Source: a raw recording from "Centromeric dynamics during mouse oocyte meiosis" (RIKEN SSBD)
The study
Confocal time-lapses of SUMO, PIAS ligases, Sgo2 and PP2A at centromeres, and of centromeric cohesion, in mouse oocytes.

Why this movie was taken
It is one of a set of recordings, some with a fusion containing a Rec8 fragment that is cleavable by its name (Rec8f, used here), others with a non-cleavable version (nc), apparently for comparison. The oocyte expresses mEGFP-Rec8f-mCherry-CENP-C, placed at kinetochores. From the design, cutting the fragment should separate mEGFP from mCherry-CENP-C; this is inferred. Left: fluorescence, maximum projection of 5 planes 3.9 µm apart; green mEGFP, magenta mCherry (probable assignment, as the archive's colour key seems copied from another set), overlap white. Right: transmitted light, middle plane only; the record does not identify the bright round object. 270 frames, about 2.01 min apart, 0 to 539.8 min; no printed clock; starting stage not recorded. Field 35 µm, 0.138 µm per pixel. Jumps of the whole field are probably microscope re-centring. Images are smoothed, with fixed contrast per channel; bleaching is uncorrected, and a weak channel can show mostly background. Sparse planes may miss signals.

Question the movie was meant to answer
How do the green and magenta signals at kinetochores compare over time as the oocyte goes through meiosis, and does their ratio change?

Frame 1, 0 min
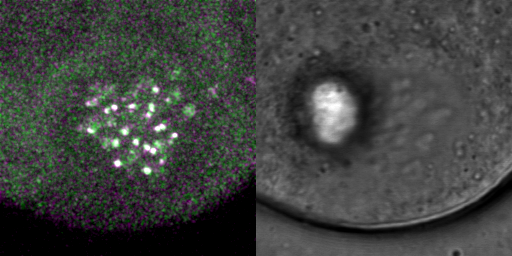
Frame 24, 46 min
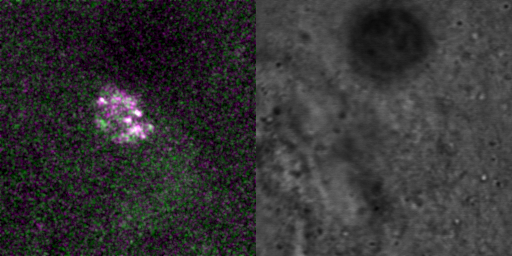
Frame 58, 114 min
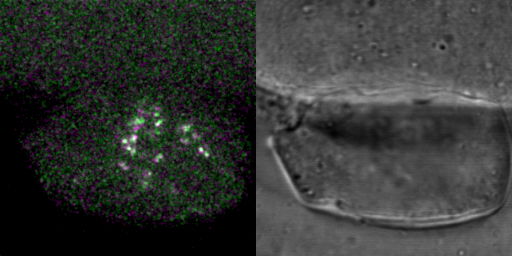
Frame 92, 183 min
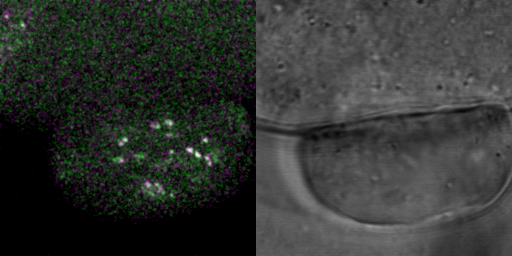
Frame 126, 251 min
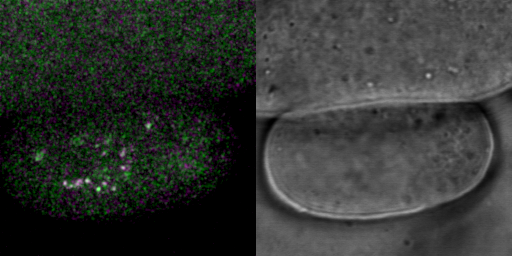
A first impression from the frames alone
Kinetochore mEGFP returns within about an hour of anaphase I, suggesting CENP-C reporter turnover. The notes measured the mEGFP-to-mCherry ratio rising from about 0.7 at 50 min to 1.0 at 72-76 min and 1.1-1.2 by 84-92 min, with mEGFP rising while mCherry hardly changed from 50 to 70 min. A covalently cut reporter cannot regain mEGFP, so cut CENP-C molecules must be diluted or replaced by uncut ones (inference). Flat mCherry with rising mEGFP is what one-for-one exchange would give, whereas net loading should also raise mCherry. In mouse oocytes CENP-A is reported to turn over very little, so fast CENP-C exchange on stable CENP-A would be informative. It would also mean that much cytoplasmic reporter escapes separase, implying cleavage concentrated at chromosomes, or that new reporter is translated quickly.

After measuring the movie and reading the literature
Cut reporter disappears from kinetochores after anaphase I
In four of four mouse eggs, a cuttable reporter at the centromeres lost much of its green half as chromosomes separated and looked two-coloured again within about 50 to 70 minutes, so most cut copies must have left; in two of the four, intact copies clearly also arrived.

What could not be tested comes first. There is no photobleaching, translation block, blot or separase inhibition, and just one dividing control oocyte. Cause and mechanism stay open.

The reporter joins mEGFP to mCherry-CENP-C through a Rec8 fragment. A cut molecule cannot regain its mEGFP, so a returning green/red ratio means the population at the kinetochore has changed.

The ratio does return. In the main movie it falls from about 1.03 to 0.74 and is back near 1.04 by 80-88 min. The same happens in all three other cleavable oocytes opened: minima 0.44, 0.39 and 0.55, with 90% of the start regained 59-71 min after anaphase onset. A non-cleavable oocyte that divides stays between 0.92 and 1.07. Depth explains part of the main movie's dip, since its cytoplasmic ratio falls from 1.16 to 1.04, but the two clearest oocytes show no cytoplasmic dip. Max projection treats both colours alike, so it should not create the ratio change; it can distort totals.

Could intact reporter simply be added? Reaching 90% intact that way would need total mCherry to rise 3.2- to 6.6-fold. In no oocyte does it exceed 1.45-fold. So cut molecules leave, in four of four; I put this at about 75%, the main movie having the thinnest margin.

Do intact molecules arrive? Here the evidence divides. In 160210_L2 and L10 mEGFP rises 3.1- and 2.1-fold, and 2.6-2.7-fold compared with the control over the same interval, while mCherry keeps pace with the control. In the main movie and 160210_L3 mEGFP rises only 1.2-1.3-fold, no more than the control's own brightening, and mCherry drops to about two thirds of the control. Those two are compatible with cut copies being lost and nothing refilling. The first reader's argument from flat mCherry is therefore not general, and in the movie it came from it is not proven.

Two mechanisms remain close. CENP-C may simply exchange, as it does within minutes in chicken cells and in fly oocyte prophase. Or cutting may destabilise the remnant, in which case the result says little about normal CENP-C. In the polar-body set of the main movie the ratio was low in two of three early frames and about 1.05 later, a weak hint that both sets recover.

The source paper could not be opened. The files are named for its Figure S4A, which probably plots this ratio (inference). I found no open paper measuring CENP-C replacement at the meiosis I-II transition in mammals. The robust, ordinary message is that a CENP-C-anchored separase sensor resets itself within about an hour.

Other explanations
1. Cutting itself marks the remnant for removal, for example through an unstable new end on the Rec8 fragment (N-end rule: recalled, not verified; a check did not find it). For: mCherry falls to x0.64-0.68 of control in main and L3. Against: not lower than control in L2 and L10 (x1.11-1.14), though refilling could hide it. About 35%, alone or with exchange; then this says little about normal CENP-C turnover.
2. Ordinary CENP-C exchange with an intact pool, independent of cutting. For: L2 and L10 gain green with steady mCherry; CENP-C is known to exchange in other cells. Against: no green gain over control in main and L3. About 45%.
3. Addition only, cut copies staying. Against: needs 3.2- to 6.6-fold mCherry rise, at most x1.45 seen. About 5%.
4. New translation as the source of intact reporter, mEGFP maturing before mCherry. Not testable; could explain the overshoot to 1.2-1.4. Cytoplasmic G/R drifts up also in the dividing non-cleavable oocyte (0.88 to 1.15). It concerns the source, not the leaving.
5. Depth, bleaching, clipping or projection. Contributes to about a third of the main movie's dip. Cannot make it in L2 or L10, where cytoplasmic G/R does not dip (1.46, 1.50, 1.64; 1.32, 1.34, 1.39). Under 5% for the ratio result; larger for absolute intensities.
6. Released mEGFP fragment re-binding kinetochores: no evidence for or against beyond plausibility; under 5%.

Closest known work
Nearest: PMC8942963 (opened in passages). FRAP in chicken DT40 cells: about 60% of CENP-C recovers in 300 s in interphase, about 30% in 300 s in mitosis. Same: CENP-C exchanges, faster outside mitosis, so replacement within an hour is unsurprising. Different: somatic cells, no meiosis. Left as new: evidence from a cuttable reporter in mouse oocytes at the meiosis I-II transition, clear for arrival in 2 of 4.
PMC10721191 (opened in passages): Drosophila oocyte CENP-C exchanges with a cytoplasmic pool in prophase I. Different: days-long prophase, fly.
PMC12436617 (opened in passages) and PMC12017502 (opened in passages): H2B-anchored separase sensors in mouse oocytes lose green at anaphase I. Same assay idea; anchored on histone; no recovery found in the passages read.
PMC9656630 (opened in passages): review; separase active in meiosis I, inactivated towards meiosis II.
PMC4191886 (opened, one passage): centrosome-anchored separase sensor, stably bound by FRAP.
PMC13679647 (opened in passages): exogenous CENP-C loads in mouse meiosis I; no MI-MII turnover in the passages read.
PMC8629431 and PMC8013787 (opened in passages): MI-MII in mouse oocytes; no CENP-C turnover in the passages read.

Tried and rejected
Raw peak ratio as sole measure: clipping pulls bright spots toward 1, so unclipped pixels were used. Single-exponential half-times: intervals too wide. One-for-one exchange from flat mCherry: not supported as general, once the non-cleavable oocyte's own brightening is counted. Depth as full cause: rejected by cytoplasmic ratio and control. Projection, averaging, excerpting: both channels share the same planes, so the ratio should survive sparse sampling; total intensities may not, and compaction changes them in the control as well. All frames were used, and the rolling median cannot create a 40-60 min trend. Non-cleavable 160212_L3 as a division control: it never divides. Cleavage limited to chromosomes: not testable, since cutting leaves cytoplasmic totals unchanged.

